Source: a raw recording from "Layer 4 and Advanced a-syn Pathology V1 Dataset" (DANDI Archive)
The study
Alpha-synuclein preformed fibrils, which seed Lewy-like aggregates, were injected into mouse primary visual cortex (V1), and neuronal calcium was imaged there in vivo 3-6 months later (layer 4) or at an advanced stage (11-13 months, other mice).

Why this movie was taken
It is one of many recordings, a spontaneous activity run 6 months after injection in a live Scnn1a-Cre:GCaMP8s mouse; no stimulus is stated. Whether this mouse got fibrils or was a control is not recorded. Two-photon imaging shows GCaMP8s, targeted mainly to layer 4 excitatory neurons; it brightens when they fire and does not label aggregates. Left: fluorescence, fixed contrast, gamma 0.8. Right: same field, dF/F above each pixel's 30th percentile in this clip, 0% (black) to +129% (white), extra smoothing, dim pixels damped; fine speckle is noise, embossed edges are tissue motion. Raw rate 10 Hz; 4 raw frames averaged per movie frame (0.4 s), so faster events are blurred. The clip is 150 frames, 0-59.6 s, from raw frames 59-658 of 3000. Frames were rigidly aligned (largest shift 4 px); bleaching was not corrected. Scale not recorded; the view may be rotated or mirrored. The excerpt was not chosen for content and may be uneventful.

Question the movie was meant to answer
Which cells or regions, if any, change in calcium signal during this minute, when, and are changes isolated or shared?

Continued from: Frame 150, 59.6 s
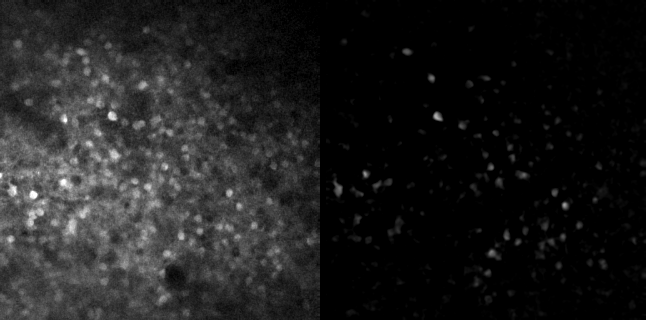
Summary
Layer 4 excitatory neurons receive thalamic input and excite one another, so they can fire without a stimulus. Spikes admit calcium, which GCaMP8s reports as a brightening that outlasts them. At 0.0-2.0 s a few somata appeared active above a broad tissue rise, but a depth shift at 1.2 s and movement at 3.2-3.6 s make that start uncertain. At 6.4 s about three quarters of the somata brightened together, and a few fired strongly. One soma beyond the dark gaps stayed high for many seconds, probably by repeated spiking, and a tight group fired twice, around 8 and 18 s. Two upper-margin somata rose together to 20.4 s before a neighbour took over. The tissue jumped at 30.0 s. A neighbouring pair then took turns at 43.6-48.8 s, and separate cells led until 59.6 s. The cells in focus also drift slowly through the clip, much more than in two other recordings of this dataset. Because the baseline spans that drift, early dF/F is partly a changed imaging depth rather than firing.

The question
Both kinds of change occur. Strong changes are mostly isolated or staggered. The best evidence is the upper-margin exchange at 20.4-23.2 s, the neighbouring pair at 43.6-48.8 s, the dense-part soma at 50.8-52.4 s, which rose while the mesh was nearly dark, and the vessel-side soma, which fired at 6.4, 15.2 and 55-58 s. Weak, brief rises are shared: at 6.4, 8.4, 14.4, 26.0 and 56.8 s about half to three quarters of the somata gain more than 5%, almost none loses as much, and the arrangement of cells shows no clear shift. Common input is the likeliest cause, best supported at 26.0 and 56.8 s, when the vessel barely brightens. Somatic peaks also cluster near 8 and 15 s more than independent timing predicts. The rises at 1.2, 3.6, 10.8, 29.6-30.0 and 48.0-48.4 s coincide with blur or displacement and cannot be separated from movement. Nothing here bears on pathology, since treatment is unknown.

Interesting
First, neighbouring somata about one soma-width apart alternate (20.4-23.2 s, 43.6-48.8 s). This could mean different inputs, inhibition between local subnetworks, or chance. I am fairly sure of the alternation, not its cause; pairwise correlations against distance over all 3000 frames, with shuffled controls, would test it.

Second, some neurons stay high for seconds (12.8-18.4 s; 45-49 s). Sustained spiking is likely, but slow calcium clearance is possible, and either might matter in synuclein-treated cortex; in other work fibril seeding raised spontaneous activity and synchrony in layer 2/3 (PMC8643497). Confidence is moderate. Simultaneous cell-attached recording, and comparison of fibril and control mice, would help.

Third, one compact soma is very bright in raw fluorescence at 38.4 and 59.6 s but shows little dF/F. It brightens slowly from about 350 to more than 600 raw units over the first half minute, as the tissue drifts, then stays near the top of the display. It may simply have come into focus and then set its own baseline; high expression or chronically high calcium would look similar. Confidence in any cause is low. A structural red marker, calcium-independent excitation and later histology, including phospho-synuclein staining, could distinguish these.

